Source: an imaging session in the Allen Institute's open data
# A motor cortex neuron earns water in bouts, and fades with some of its neighbours

For 22 minutes, one neuron in the motor cortex of a mouse controlled the animal's water supply. It did the job well for seven minutes, then fell nearly quiet for almost two. It came back within a couple of seconds, worked, and faded again. There were four such cycles, each working spell shorter than the last.

The neuron did not fail alone. Several neighbours faded with it, while two others became more active. Each time it came back, the brain shifted by several micrometres, as it might if the animal had stirred. A sudden improvement early in the session, which would ordinarily be called learning, only returned the cell to the level it had shown at rest. In this mouse, success seems to have depended mostly on a slow state of the circuit, and perhaps of the whole animal.

## The circuit and the task

Layer 2/3 of primary motor cortex is a sheet of interconnected excitatory and inhibitory neurons. It combines input from sensory cortex, frontal cortex and thalamus, and passes the result to the deeper cells that command movement. A brain-computer interface gives one of these neurons an artificial job, so that the link between cell and outcome is known exactly.

The mouse was a five-month-old female, head-fixed in a tube, whose excitatory neurons made the calcium indicator jGCaMP8s. Eighteen cells chosen by the experimenter, 125 µm deep, were imaged about 19 times a second. One was the conditioned neuron. The other 17, here called its neighbours, had no effect on the apparatus.

Each trial began with a sound cue and a water spout out of reach. Whenever the conditioned neuron's brightness exceeded a threshold, the spout stepped closer, and it stepped faster the brighter the cell was. If it covered 6 mm within 10 seconds, a lick released water. The next trial then waited for the cell to dip below threshold.

About two and a half minutes of rest and six imaged preliminary trials came before the main run of 126 trials. During that run the experimenter cut the gain, the spout speed earned by a given brightness, to 68% and then 48% of its starting value. Later the gain was raised, and finally the threshold itself was lowered and readjusted. The mouse's earlier training is not recorded.

In other work with this task, the conditioned neuron roughly doubled its activity over 40 trials, while most surrounding cells changed little (Daie and colleagues, 2026, bioRxiv preprint). That study limited its trial analyses to the first 40 trials. Much of the interest here lies beyond that point.

Activity below is given as percent brightness above each cell's own quiet level, allowing for a gradual dimming of the whole image. It is an indirect measure of firing, also affected by brain movement and background glow from surrounding tissue.

## The conditioned neuron works in shrinking bouts

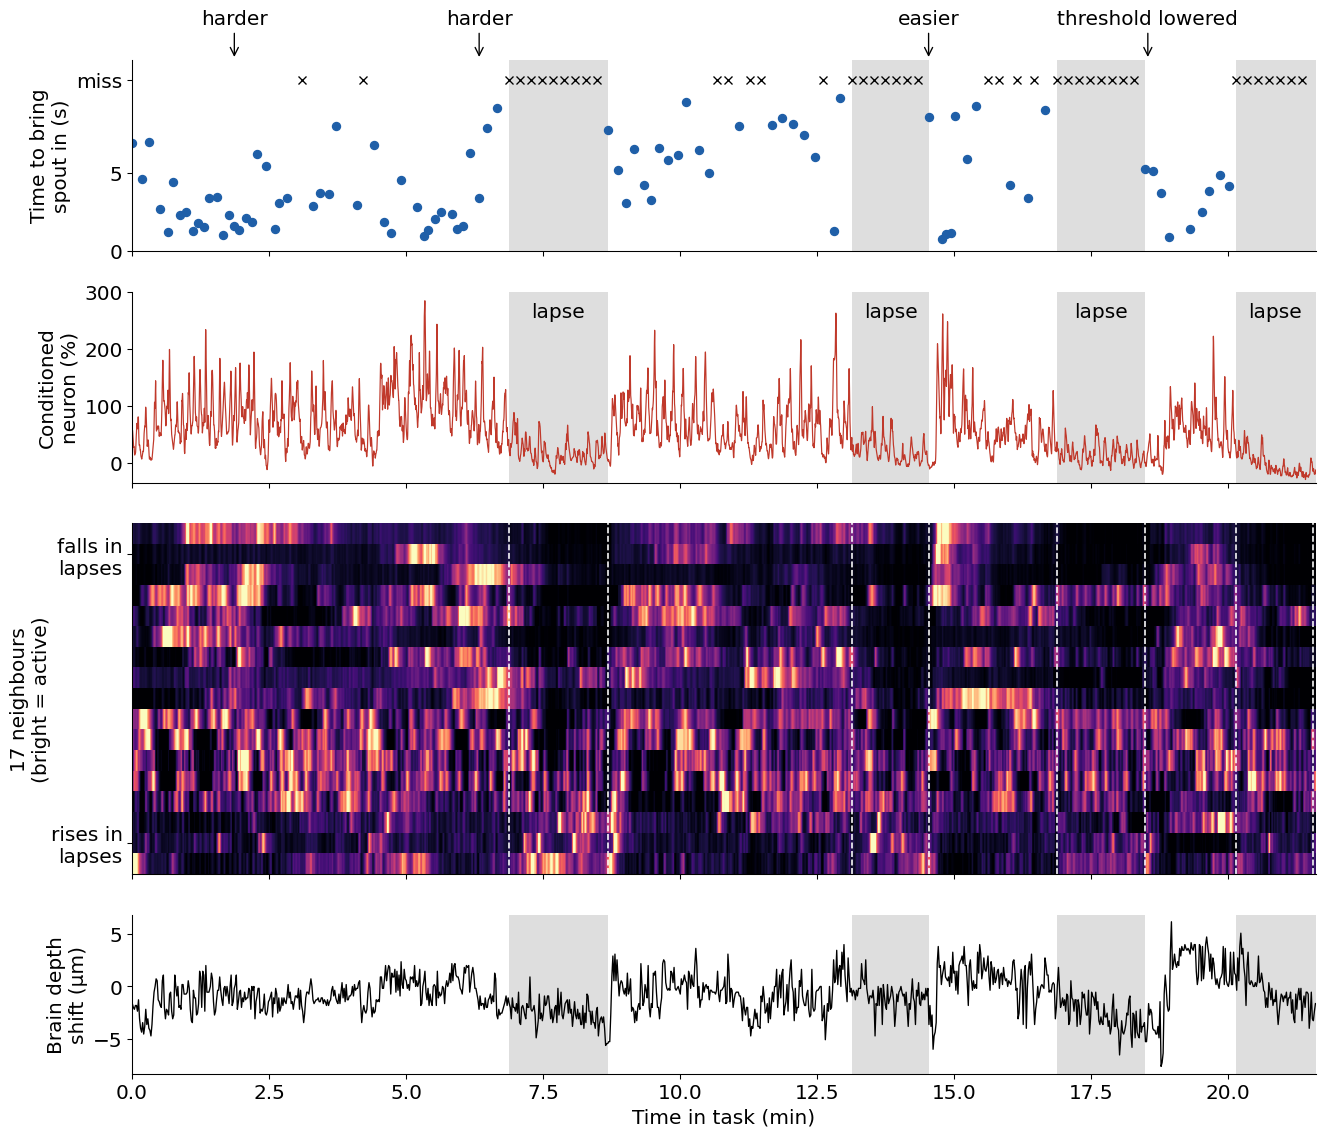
The neuron earned water on 84 of the 126 trials, and its failures came in runs. A success followed 86% of successes but only 27% of misses. The outcome flipped 23 times, half as often as when trials of similar difficulty were put in random order.

Four lapses of seven to nine consecutive misses, grey in the figure, held 31 of the 42 failures. They lasted 108, 84, 96 and at least 84 seconds. The working bouts before them shrank from 412 seconds to 268, 139 and 100. The neuron averaged 71% above its quiet level during bouts and 13% during lapses. On a typical lapse trial it produced one of the 13 steps needed.

A harder task and a dimmer image directly account for few of these misses. The image faded by about 24% over the run. Had the gain stayed at its starting value and the image not faded, the same activity would have won only 3 of the 31 lapse trials, or 8 if this cell's own steeper fading is allowed for. In contrast, it would have won at least 8 of the 11 misses scattered within bouts. In a lapse, the drive was largely gone. Difficulty may still have provoked its loss, since the first lapse began about three trials after the deepest gain cut.

Mice in sensory tasks are known to alternate between engaged and disengaged states lasting minutes, which are related to pupil size and spontaneous movement (Hulsey and colleagues, 2024, Cell Reports). The lapses here could be such states seen through one neuron. Waning thirst or fatigue could explain the shrinking bouts, although the changing settings, the dimming and a larger reward from mid-session make that a guess.

## A lapse changes which cells are active

The neighbours' average activity fell from 46% in bouts to 26% in lapses, a larger drop than appeared with any other placement of the lapses in time. About six neighbours fell clearly, and nine showed no reliable change. Two did the opposite and roughly doubled, from 17% to 33% and from 14% to 29%. Both were more active in every lapse than in the bouts on either side. Their rise argues against a simple loss of light or of background glow.

The difference was not confined to drinking. More than two seconds from any lick on the spout, the neighbours still averaged 39% in bouts and 25% in lapses, and the conditioned neuron 44% and 12%. Nor was it simply a change of focus. At moments when the brain lay at the same depth, the conditioned neuron averaged 57% in bouts and 13% in lapses, and the neighbours 43% and 25%. A stricter allowance for motion in all three directions and for elapsed time did halve the conditioned neuron's difference, and trimmed the neighbours' by a quarter.

The neighbours reflected a lapse but did not forecast it. Their activity in the second before the cue distinguished lapse trials from working trials with 74% accuracy in cycles held out for testing, and brain position gave 72%. But the previous trial's outcome alone gave 86%. Among trials that followed a miss, the neighbours scored about 56%, close to chance, and they flagged none of the four trials that opened a lapse. Some of their change may thus be a consequence of going without reward.

A known mechanism could produce changes in both directions. In the deeper output layer of mouse motor cortex, movement suppresses some neurons and excites others, and the excitation depends on noradrenaline (Schiemann and colleagues, 2015, Cell Reports). A similar signal could be at work here, but neither neuromodulators nor pupil size were measured.

## The neuron fades slowly and returns abruptly

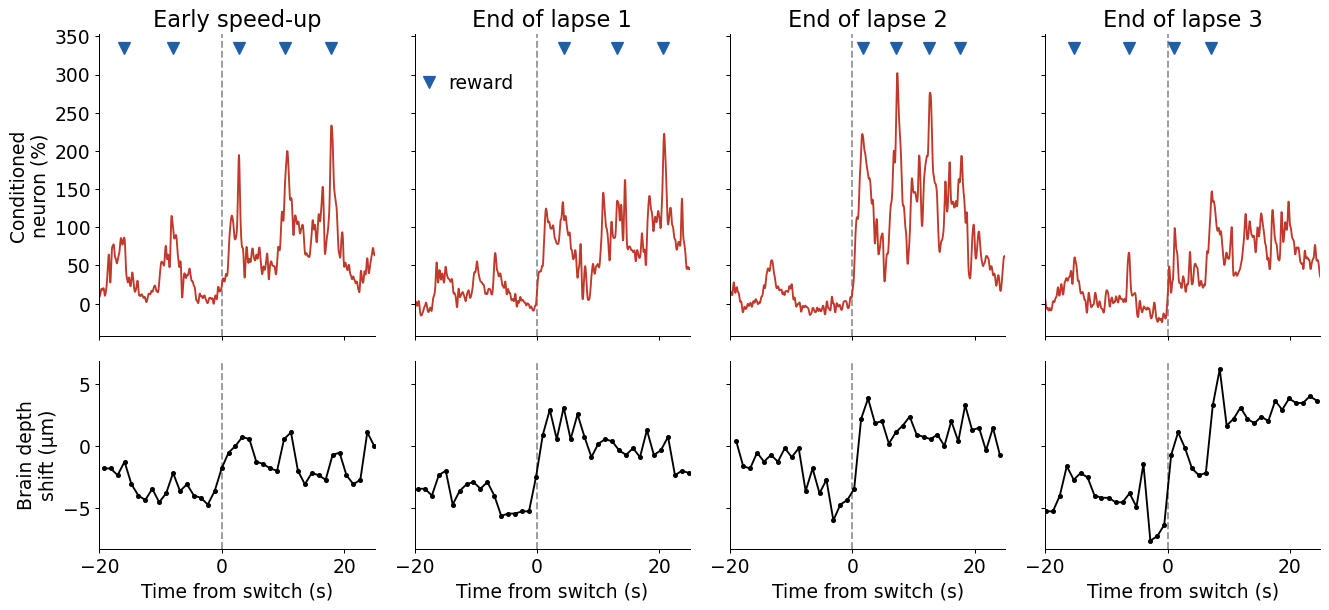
Going into a lapse took most of a minute. The conditioned neuron averaged about 70% a few trials beforehand, 51% on the last success, 28% on the first miss and 6% from the fourth miss on. The decline was thus under way before the run of misses began.

Coming out of the first two lapses took about two seconds. The cell jumped from its quiet level to 100% and 159%. It began to rise before the spout moved, and two to four seconds before any water, so reward did not start these recoveries. The gain had been raised just before the second, but the spout had been still for several trials and could not have signalled the change.

The third lapse ended differently. The experimenter lowered the threshold until weak activity was enough, and the mouse collected two easy rewards. It licked within a tenth of a second of the spout's arrival both times, so it was still attentive and willing to drink. The neuron stayed low through both, then rose in two steps over the next two trials.

Each recovery came with the same mechanical signature. The brain sat at one extreme of its depth range for a few seconds, then moved 5 to 8 µm the other way. These were the three largest shifts in that direction in the whole run. A change of posture or of blood volume on arousal would be a plausible cause. Part of each jump may be the cell moving into focus. Across 4 µm of depth, its average ranged from 27% to 92% in bouts, though only from 7% to 15% in lapses.

The neighbours followed no fixed script. One group began to rise several seconds ahead of the conditioned neuron at the first recovery, and a different group did so at the second. With so few events, no cell can be named as the trigger.

## The early improvement came as a step

Over the first nine trials, counting the preliminary ones, the neuron took a median of 6.7 seconds to bring the spout in. Over the next twelve it took 2.3 seconds, at the same settings. Its activity doubled, from 40% on the first two trials of the main run to 84%.

This resembles the rapid learning reported for the task. Yet it happened as a step, 23 seconds into the run, together with a depth shift of about 4 µm (left column of the figure above). It may have been a switch like the later recoveries, although the brain already lay at its working depth during the slow preliminary trials. It is also possible that the mouse had just discovered what pays. One session cannot separate the two.

After the step there was little sign of further growth. When the gain fell to 68%, the cell averaged 87%, and successful trials still took a median of 2.5 seconds. In the bout at 48% gain it averaged 67%, a drop that may partly reflect its own fading, and successes took 6.5 seconds. The circuit did not make up for the harder task by driving the neuron harder.

The cue itself contributed little, as expected if the cell was chosen for a weak cue response, as in the published study. After a success, the neuron was at 58% before the next cue, typically only four seconds after the reward, and gained 13 percentage points in the following seconds. After two misses it sat at 11% and showed no prompt rise. Within the first bout, a higher level before the cue foretold a faster trial (rank correlation −0.72 with trial time). Some of that is built into the task, since an active cell starts moving the spout at once.

## The neuron's peak comes too late to help

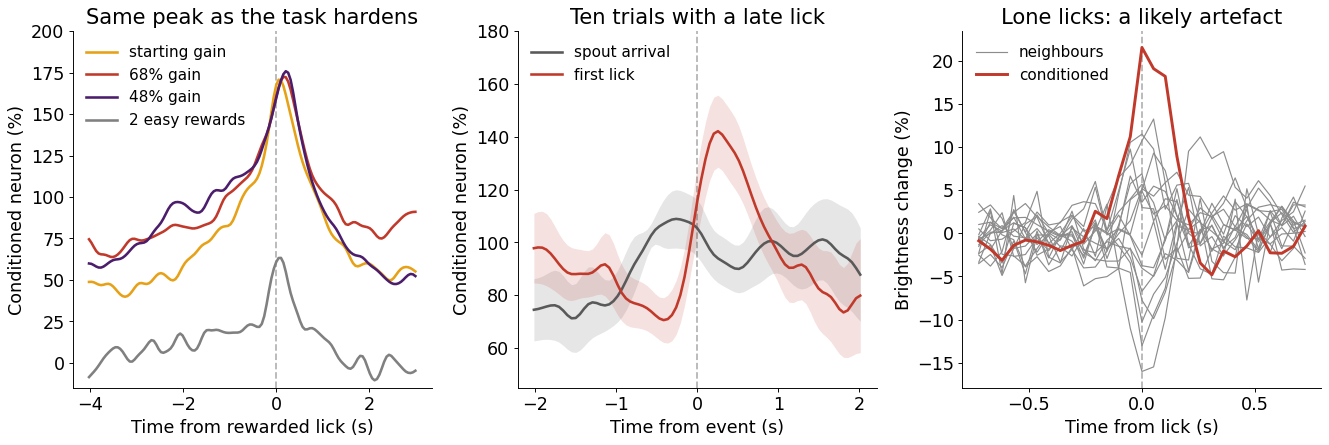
On successful trials the conditioned neuron climbed from 60% four seconds before the rewarded lick to 108% half a second before it. Some such ramp is guaranteed, because activity is what brings the reward. The peak is more informative. It reached about 170% some 0.15 seconds after the lick, and was almost identical at all three gains. On 62 of the 84 successes, the cell was brightest after the spout had already arrived.

The peak followed the mouth more closely than the spout. On ten trials the mouse was slow to lick, waiting a median of 1.9 seconds. The cell stood at 99% just after the spout arrived and 137% just after the lick, and was higher at the lick on eight of the ten.

This could mean that the neuron takes part in starting a lick, but some of the peak is probably optical. At 39 lone licks, the cell brightened by about 22%, more than any other, while some neighbours dimmed by as much as 16%. Both changes appeared and vanished within about a third of a second, with no lingering calcium tail. That is the pattern expected if the jaw jolts the brain. Because the apparatus responded to brightness whatever its cause, undetected licks at the approaching spout may have supplied some steps.

At the two easy rewards ending the third lapse, the neuron reached only 58% and 50%, against an average of 165% at the 75 earlier rewards. But it started low, as the lowered threshold allowed. Relative to the moment before, it brightened by 18% and 45%, much like the usual 34%. The likeliest reading is a slow, state-dependent drive, topped in either state by a brief lick-related event that may be largely movement.

## Slow neighbours keep their own time, but reward responses hold

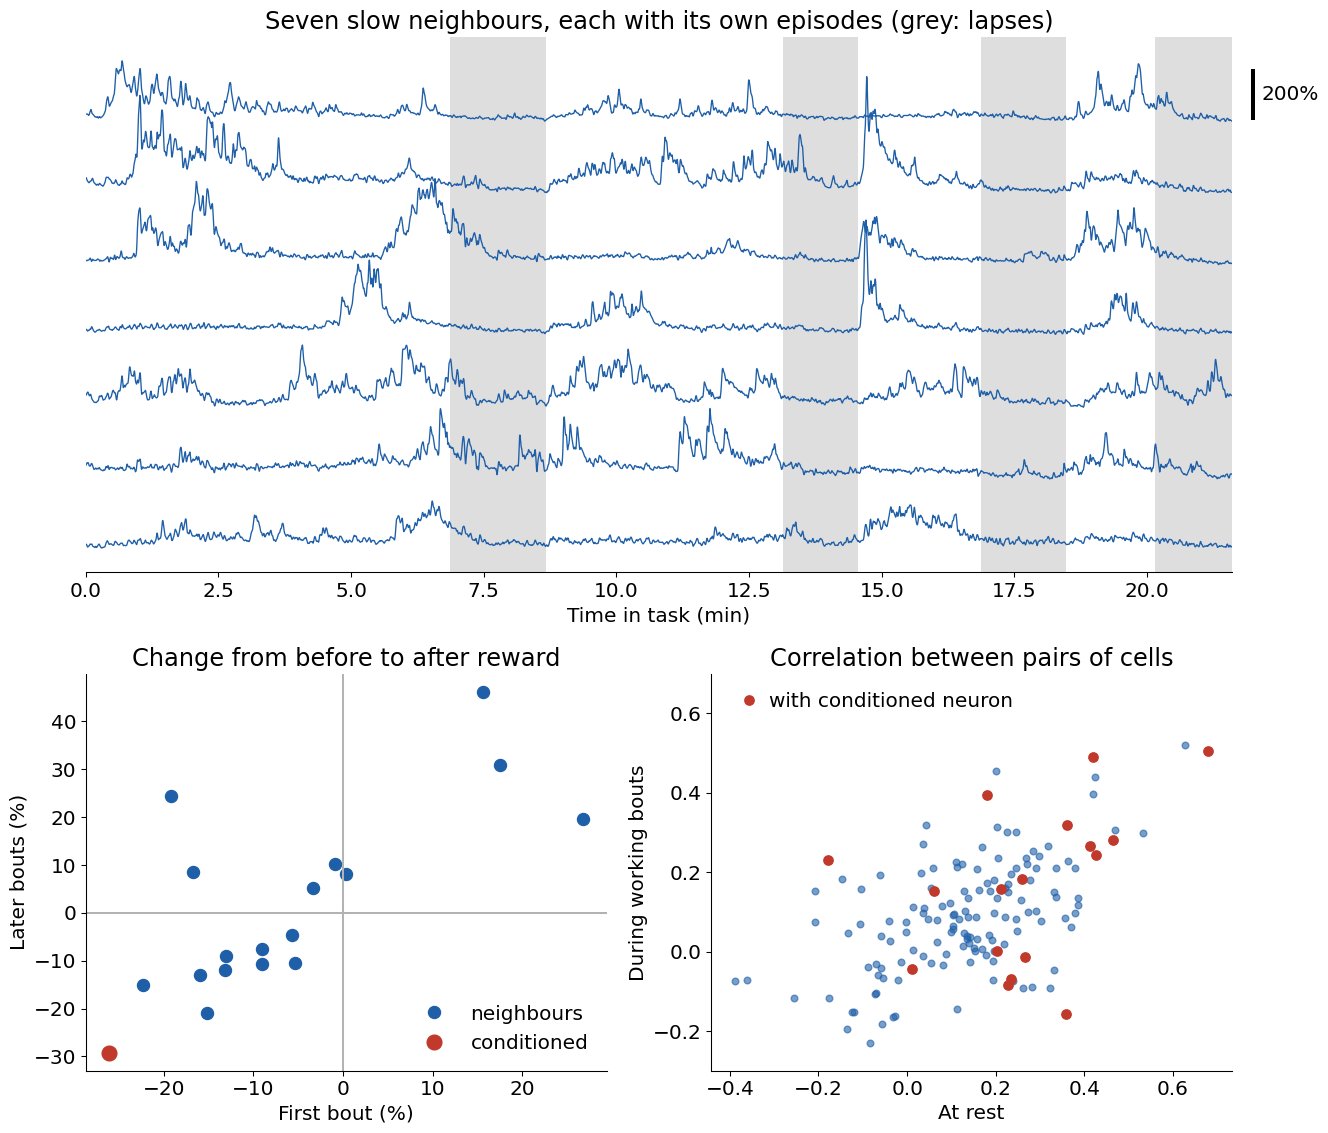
The working state was not one fixed pattern. The seven slowest neighbours were active in long episodes, the longest in each cell lasting 20 to 53 seconds and spanning several trials. Within bouts and lapses, their fluctuations persisted for 13 to 26 seconds, compared with 2 seconds in the conditioned neuron.

Each of these slow cells was strongly active for only 8 to 17% of working time, and their timing was nearly independent. The median correlation between two of them in bouts was 0.08. Four or more were on together 1 to 2% of the time, no less often than by chance, and several rose at once at the second recovery. A cell that dominated one bout could be almost absent from the next while the conditioned neuron went on earning water.

Because the episodes are so individual, one shared arousal signal or one shared movement cannot be their whole cause. A guess is that the working state permits them, while separate inputs or each cell's own excitability decide when they occur. Slow clearance of calcium could also make them outlast the firing behind them.

Responses around reward were steadier. From just before the reward to one to two and a half seconds after it, three neighbours rose by 23 to 30 percentage points and nine fell by 5 to 19. The mouse was still licking then. The three rises survived an allowance for brain movement, but some of the falls may reflect movement or background glow. All twelve kept their direction from the first bout to the later ones, and across all neighbours the early and late responses correlated at 0.68. Two of the slow cells did reverse, from falling to rising. Most responses thus outlasted the lapses, as they would if driven by fixed inputs tied to approach and drinking.

## The resting circuit already held much of the pattern

The conditioned neuron did not need the task to be active. At rest, before the trials, it averaged about 80% after allowing for the brighter image, as high as in working bouts. At the starting gain, that activity would typically have brought the spout in within two to three seconds. Its brightest moments were 2.4 to 2.7 times its low level at rest, 2.6 to 3.0 times in bouts and 1.8 to 2.1 times in lapses. It was the lapses and the slow opening trials that departed from rest.

Its partnerships were also in place. Its closest partner at rest, with a correlation of 0.68 over second-to-second fluctuations, remained its closest in bouts (0.51) and lapses (0.59). Across all 153 pairs of cells, resting correlations predicted those in bouts at 0.54, and at 0.47 after removing the signal common to all cells. Randomly relabelled cells never exceeded 0.33. The resting estimate is rough, since the two short rest periods agreed with each other at only 0.21, and shared background glow may contribute. Still, the task seems to have drawn on existing connections or common inputs.

## What this session suggests

In this one mouse, a neuron's ability to earn water rose and fell with a minutes-long state that also involved some of its neighbours and the position of the brain. Its working level of activity and its closest partner were there before the task began, and it did not grow stronger when more was demanded.

The proposed explanation is that success drew on a drive the cell already had, which was withdrawn and restored as arousal, effort or posture changed. Eighteen hand-picked cells, with no measure of pupil or limb movement, cannot establish that, and they do not rule out the connectivity changes found in other work. They do show that a conditioned neuron can double its signal, lose it and regain it several times in twenty minutes, so an early rise alone is weak evidence that its circuit has been rewired.

